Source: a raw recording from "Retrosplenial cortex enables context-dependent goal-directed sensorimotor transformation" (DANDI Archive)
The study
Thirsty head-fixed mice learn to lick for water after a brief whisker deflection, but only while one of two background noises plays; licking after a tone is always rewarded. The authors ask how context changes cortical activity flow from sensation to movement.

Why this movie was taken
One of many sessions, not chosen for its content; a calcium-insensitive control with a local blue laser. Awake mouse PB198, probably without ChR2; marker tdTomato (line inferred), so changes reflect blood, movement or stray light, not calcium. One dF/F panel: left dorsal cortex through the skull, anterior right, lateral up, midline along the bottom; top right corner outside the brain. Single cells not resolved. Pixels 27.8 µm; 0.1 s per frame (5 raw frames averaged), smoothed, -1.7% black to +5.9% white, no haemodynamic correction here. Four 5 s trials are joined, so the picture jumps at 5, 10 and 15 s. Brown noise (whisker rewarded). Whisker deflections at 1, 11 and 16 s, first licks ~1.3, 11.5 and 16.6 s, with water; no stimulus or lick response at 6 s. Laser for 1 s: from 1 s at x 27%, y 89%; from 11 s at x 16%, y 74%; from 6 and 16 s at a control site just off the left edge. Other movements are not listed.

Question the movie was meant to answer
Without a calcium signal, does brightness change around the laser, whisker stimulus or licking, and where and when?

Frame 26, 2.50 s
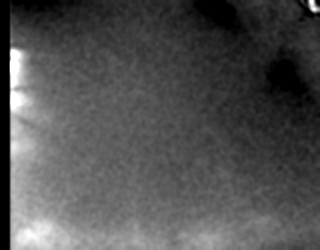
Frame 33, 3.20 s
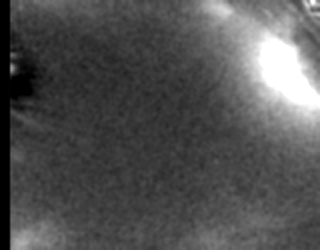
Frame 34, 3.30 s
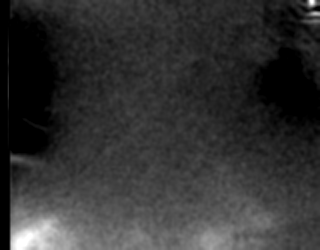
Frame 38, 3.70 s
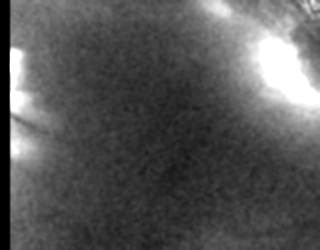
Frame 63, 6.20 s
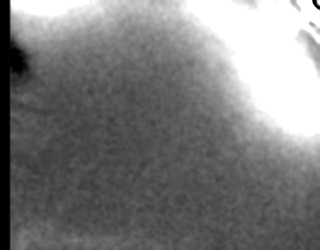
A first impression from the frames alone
Medial brightening starts at a similar delay after the deflection although first-lick time varies. Seen: weak medial or midline brightening is first noted at about 1.1, 11.1 and 16.2 s, or 0.1-0.2 s after each deflection. First licks come at 0.3, 0.5 and 0.6 s. The large midline jump is less regular: it follows first lick at 1.5 s but precedes it at 11.3 and 16.4 s. Inference: an early component may be tied to the stimulus (startle, whisking, breath or bracing), with a second tied to licking. A signal this early, before licking and without a calcium sensor, could be mistaken for sensory or premotor activity. Only three trials, at 0.1 s resolution, and the first trial was already unsettled before its deflection.

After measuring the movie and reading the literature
Midline brightens before the lick reaches the spout
In two mice whose brain glow is not expected to report nerve activity, the midline brightened and the outer edge darkened within 0.1-0.3 s of the cue in 9 of 10 trials with a lick, before the tongue reached the spout, most likely because the brain shifted as the animal began to move.

What cannot be tested comes first: there is no face, body or breathing record and no raw fluorescence, so brain displacement and movement onset are inferences. The sample is ten lick trials from two mice.

In the main movie the midline rose by 0.7% within 0.1, 0.1 and 0.2 s of the three deflections, while spout contact came at 0.3, 0.5 and 0.6 s. The reader's timing holds. By itself, though, only one of the three rises exceeds quiet fluctuations, and it is not confined to medial cortex. The stronger sign is a pair of changes: midline up while the anterior-lateral rim falls. That pair occurs within 0.3 s of the cue in 3 of 3 main lick trials and 9 of 10 overall, including tones, but at only 8 of 518 quiet pseudo-cues. All ten lick maps resemble one another (r 0.70-0.99); the laser-on catch trial does not (r 0.15). Vessel-like texture, taken from another recording of this mouse, also appears within 0.3 s in all three main trials beyond its quiet range. A shift or tilt of the brain under the skull fits best; blood volume may add a slower part.

Some measurements go against this. The only clean whisker miss shows a weak map of the same shape (r 0.86), as large by projection as the 16 s lick trial, though that movie makes such maps in 14 of 131 quiet moments. A no-stimulus trial in the other mouse also resembles it (r 0.83). In rec_16214368 the texture change at the cue is within its quiet range. The shape is thus a movement-like state that also occurs without licking; cued licks make it large and prompt.

Is it locked to cue or lick? First change is less variable from the cue (SD 0.04 s) than from contact (0.11 s), but the search rule favours the cue and is met by chance in 14-19% of quiet pseudo-cues in four movies, and first change still correlates with lick latency (r 0.61). Two separate components, one for stimulus and one for lick, are not shown. The source supplies a simpler account: jaw opening begins 103 +/- 12 ms after rewarded deflections, and 'lick' means spout contact. The change is early relative to contact, not demonstrably to movement.

The source probably plots the averaged control and says its retrosplenial dynamics were absent there; its dF/F Methods, as read, give no motion or blood correction. The nearest paper opened, PMC8285666, reported positive midline signals in tdTomato mice, and PMC12119086 names licking as a driver of brain movement. What remains is the opposite-sign rim and the pre-contact timing in single trials: a useful caution of a known kind, which does not show that the source's averages are contaminated.

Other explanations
1. Cue-bound startle or whisk, independent of deciding to lick (15%). For: short delay; first-change SD 0.04 s from cue against 0.11 s from contact (10 trials; bootstrap 95% of the difference 0.017-0.103); a weak same-shaped map in the one whisker miss. Against: joint test fails in that miss; the shape is common in quiet time in that movie. The timing comparison is biased toward the cue: the search starts at the cue, takes the first of three threshold crossings, bins are 0.1-0.15 s, and the rule is met by chance in 14-19% of pseudo-cues in four movies (0 of 20 in the fifth). First change still correlates with lick latency (r 0.61). Undecided.
2. Blood-volume change as main cause (8%): the opposite-sign rim jump within 0.1-0.2 s is fast for it; may feed the slower 1-2 s plateau.
3. Spontaneous breathing or fidget (5% for all trials; possible for the 1 s and 16 s midline rises singly).
4. Laser light (<2%): flat in the catch trial, same map in the no-laser movie.
5. Calcium: not expected from tdTomato, but the line is inferred (the file says jRGECO1a).
Processing: 5-frame averaging (15 in rec_16214362) can smear onset by up to one frame; a per-pixel baseline subtraction cannot make a cue-timed change; 0.8 px smoothing cannot make the broad map; clipping distorts the rim and posterior corner; trial joins lie 1 s before main cues. Projecting or averaging the raw data therefore does not create the event but limits its timing. Excerpting limits the sample: clips are short and not random.

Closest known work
PMC8285666 (opened, passages), nearest; whisker cue to delayed lick: tdTomato controls show no clear rapid whisker response but 'some positive intrinsic optical signals' in midline and frontal regions, smaller than with RCaMP. Same: midline brightening without calcium. Left as new here: rim darkening of opposite sign, onset at 0.1-0.2 s before spout contact, in single trials.
PMC12119086 (opened, passages): GFP controls brighten about 1% at locomotion onset; names locomotion onset, chewing and licking as the strongest drivers of brain movement. Differs: no licking task or this timing in the passages read.
PMC13326863 (opened, passages): tones trigger whisking at 67-100 ms, with whole-body twitches. Differs: no optical control found in passages read.
PMC9905016 (opened, passages): sounds evoke small stereotyped movements, some startle-like <50 ms. Differs: electrophysiology.
PMC13313688 (source, opened): above.
PMC9518861 (not opened): activity-independent channel used to remove motion artefact.

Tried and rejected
A separate early component with its own map: 11 s trial against it; the 16 s trial has one differing weak frame; not shown.
Onset at 20%/50% of peak: unreliable, stepped rise and clipped rim.
Posterior corner box: clipped.
Laser as cause: catch trial flat.
rec_16214337 whisker trials as negatives: cue at the trial join, no baseline.
My earlier claim of no comparable event in no-lick trials: withdrawn after a check (miss r 0.86; no-stimulus trial r 0.83; map-shaped events in quiet time in three movies).
First script failed on an import. Searches 25 and 28 gave no on-point paper for body-driven brain motion.

